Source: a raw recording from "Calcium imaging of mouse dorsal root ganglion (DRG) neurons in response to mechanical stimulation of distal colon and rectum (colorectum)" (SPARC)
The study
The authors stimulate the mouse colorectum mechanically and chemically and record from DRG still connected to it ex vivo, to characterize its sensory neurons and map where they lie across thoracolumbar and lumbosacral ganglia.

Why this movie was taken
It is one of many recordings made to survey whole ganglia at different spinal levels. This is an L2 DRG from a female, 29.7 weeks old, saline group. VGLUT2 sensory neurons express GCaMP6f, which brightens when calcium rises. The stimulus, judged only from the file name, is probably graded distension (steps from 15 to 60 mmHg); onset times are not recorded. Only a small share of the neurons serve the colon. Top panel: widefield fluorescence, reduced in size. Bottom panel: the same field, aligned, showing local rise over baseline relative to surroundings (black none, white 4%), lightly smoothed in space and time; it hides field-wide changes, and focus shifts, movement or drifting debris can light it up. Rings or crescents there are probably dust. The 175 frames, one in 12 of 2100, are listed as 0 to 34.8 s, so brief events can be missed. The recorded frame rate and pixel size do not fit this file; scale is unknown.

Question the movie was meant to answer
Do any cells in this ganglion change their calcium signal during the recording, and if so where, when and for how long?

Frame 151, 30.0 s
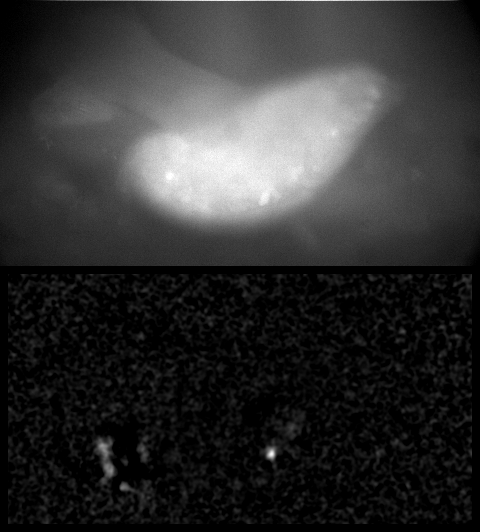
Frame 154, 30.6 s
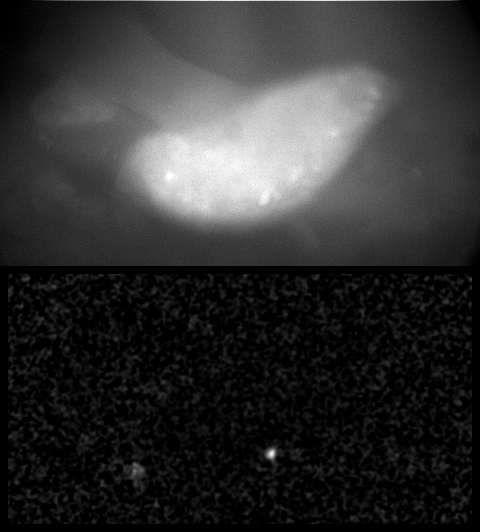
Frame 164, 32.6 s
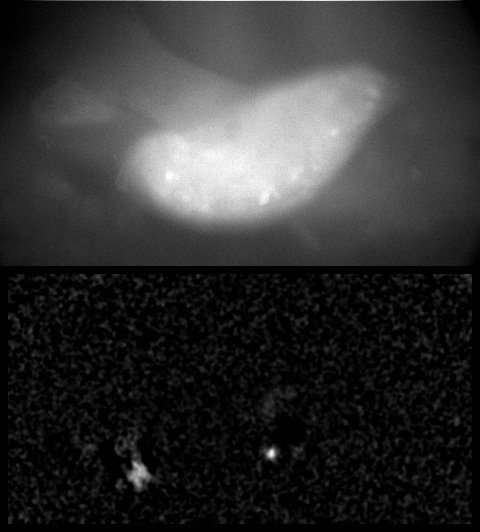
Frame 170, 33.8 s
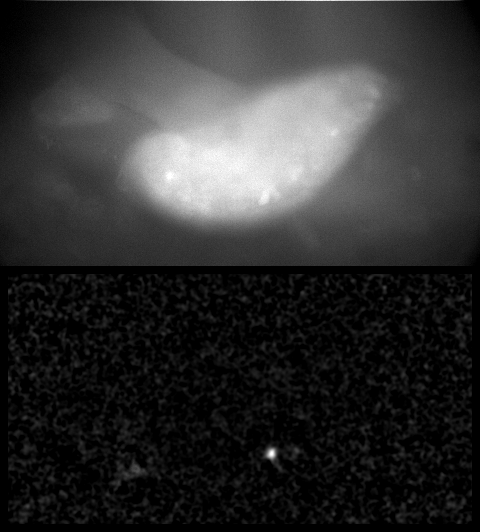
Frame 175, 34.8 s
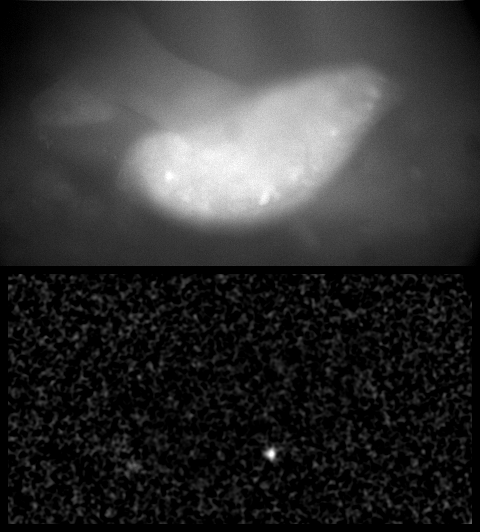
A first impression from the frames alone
One L2 neuron gives a strong, fixed, soma-sized calcium rise in the fourth presumed distension after silence in the first two. Seen: a compact spot strengthens from about 28.4 s to roughly 5% above its surroundings and keeps its place while the rim tissue swings through both phases and its near-blank middle. The same site shows only about 1% in the third presumed step and nothing convincing in the first two. Established: spikes invading a DRG soma admit calcium and brighten GCaMP6f. Inference: if pressure rises from step to step, this looks like a high-threshold stretch afferent. L2 would be an unusual level for one, since the tracing cited in the summary (PMC11263295) did not list L2 among labelled ganglia. Sensitization by repeated steps or coincidental spontaneous firing would look the same in a single series.

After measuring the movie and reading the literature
One neuron's calcium rise outlasts presumed bowel stretch
One sensory neuron in one L2 ganglion recording truly brightened by about 5%, mostly during the fourth presumed stretch, and stayed bright for the remaining 3.8 s after the tissue moved back; without a pressure record or a confirmed repeat, whether stretch caused it cannot be told.

The tests that would settle the cause cannot be run: there is no pressure record, tracer, full-rate file or confirmed repeat, and the recording stops 3.8 s after the last presumed release. What follows rests on one cell in one movie.

The first reader was right that this neuron brightens. In the raw fluorescence a soma-shaped patch on the convex margin, beside the brightest steady cell, rises about 5% over its local ring, while the neighbour falls slightly. None of 565 random ganglion sites does this; the largest reaches 1.0%. The rise is 4.8-6.0% with no registration, global registration or local registration with the cell masked out, and simulated shifts or blur change the signal by at most 0.3%. The derived panel's smoothing did not create it. Every twelfth frame was kept, so single spikes are invisible, but a rise lasting seconds is not a sampling product.

The stimulus is inferred from tissue shifts: 13.0/18.0, 19.6/24.6 and 26.0/31.0 s, with a weaker first step near 6.5/11.6 s, like the four 5-s steps in the source paper. Rising pressure order is assumed.

Steps one and two give nothing, step three about 1%, and the main climb lies in step four. That order fits a high-threshold afferent. What fits poorly is the end: the signal does not fall after release, though GCaMP6f in these somata usually recovers in 1-2 s. In other ganglia 19 of 24 sites chosen for high fluorescence in the last step fell to a quarter or less in that time and 1 of 24 stayed high, a rough and selected comparison. Strong firing can also leave prolonged signals. Small activity before step three and a dip within it look against pressure coding, but they were picked after seeing the trace and are near the size motion can produce.

The sister movie Lyr2_2 shows the same ganglion with this cell flat and one other cell active out of step. Similar contrast and no ghost lean towards a separate run, but a second simultaneous plane is not excluded.

I favour ongoing activity or slow calcium loading (about 50%) over a distension-recruited afferent with outlasting firing (about 35%). This is a weak preference, hence "cannot tell".

The nearest paper is PMC7991386: same preparation, high-threshold class, L2 surveyed, 38.8% of 456 colorectal neurons in T12-L2. Tracing does not list L2 (PMC11263295). Spontaneous DRG calcium activity is published too (PMC11017743). What is left is a single unrepeated, untraced example of a rise outlasting presumed release.

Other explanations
1. High-threshold colonic afferent recruited by step 4, with firing outlasting it, slow calcium clearance or sensitisation by repetition: about 35%. For: the step order 0, 0, about 1, about 5%. Against: no decay after release; weak pre-step activity; silent in Lyr2_2 if that is a separate run.
2. Neuron of another target driven by movement of the preparation: about 8%; untestable without tracer.
3. Damage-related calcium overload: about 5%; ramp without decay fits, small amplitude does not favour it.
4. Motion, focus, debris or display artefact for the 5% rise: about 2%; tested and contradicted. For the roughly 0.3-0.5% pre-step-3 activity an artefact remains possible.
Lyr2_2 status: shifts match at a 2.15 s lag (r 0.98), which either a repeated program or a simultaneous camera would give; within-step jitter does not correlate convincingly. The event leaves no ghost there. Contrast of the bright neighbour is nearly equal in the two movies (1.192, 1.187), so the planes look similar there and a simultaneous 5% rise should have leaked: this leans to a separate run. Against it: a bump at (356,113) appears at the same relative time in both movies, and the source describes simultaneous two-plane recording.

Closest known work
PMC7991386 (opened, main text): nearest. Same preparation, HT class, L2 surveyed. What differs: one cell whose rise does not fall for 3.8 s after presumed release; not described in its text.
PMC6513768 (opened, part): same method in L5-S1; GCaMP6f usually returns in 1-2 s, summation above 0.5 Hz.
PMC11263295 (opened, passages): CTb tracing; proximal colon none at L2-S2; distal colon L6, S1, T13-L1, few at T10-12 and L5. L2 is not listed, as the reader said, but the functional survey above includes L2.
PMC11017743 (opened, passages): spontaneous calcium activity in L4 DRG in a mouse inflammatory-pain model, verified by lidocaine; in vivo GCaMP6s. Precedent for the preferred reading.
PMC6288476 (opened, passages): high-threshold serosal and mesenteric classes, silent afferents; no after-discharge passage found.

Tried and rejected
Rejected for the 5% rise: motion and registration (unregistered, global and local masked registration agree), focus change, saturation, bleaching, chance noise (565 sites).
Ghost of the event in Lyr2_2: none (beta -0.013, null SD 0.028). Simultaneity of Lyr2_2: not settled.
Shear movie (other3): no comparable event above about 2% in the bright mask.
Bump at (356,113), about 1%, at the third release in both L2 movies: possible motion or shared event, not resolved.
My first version leaned on the pre-step-3 activity and mid-step dip to reject a stretch response; I now treat both as suggestive only.

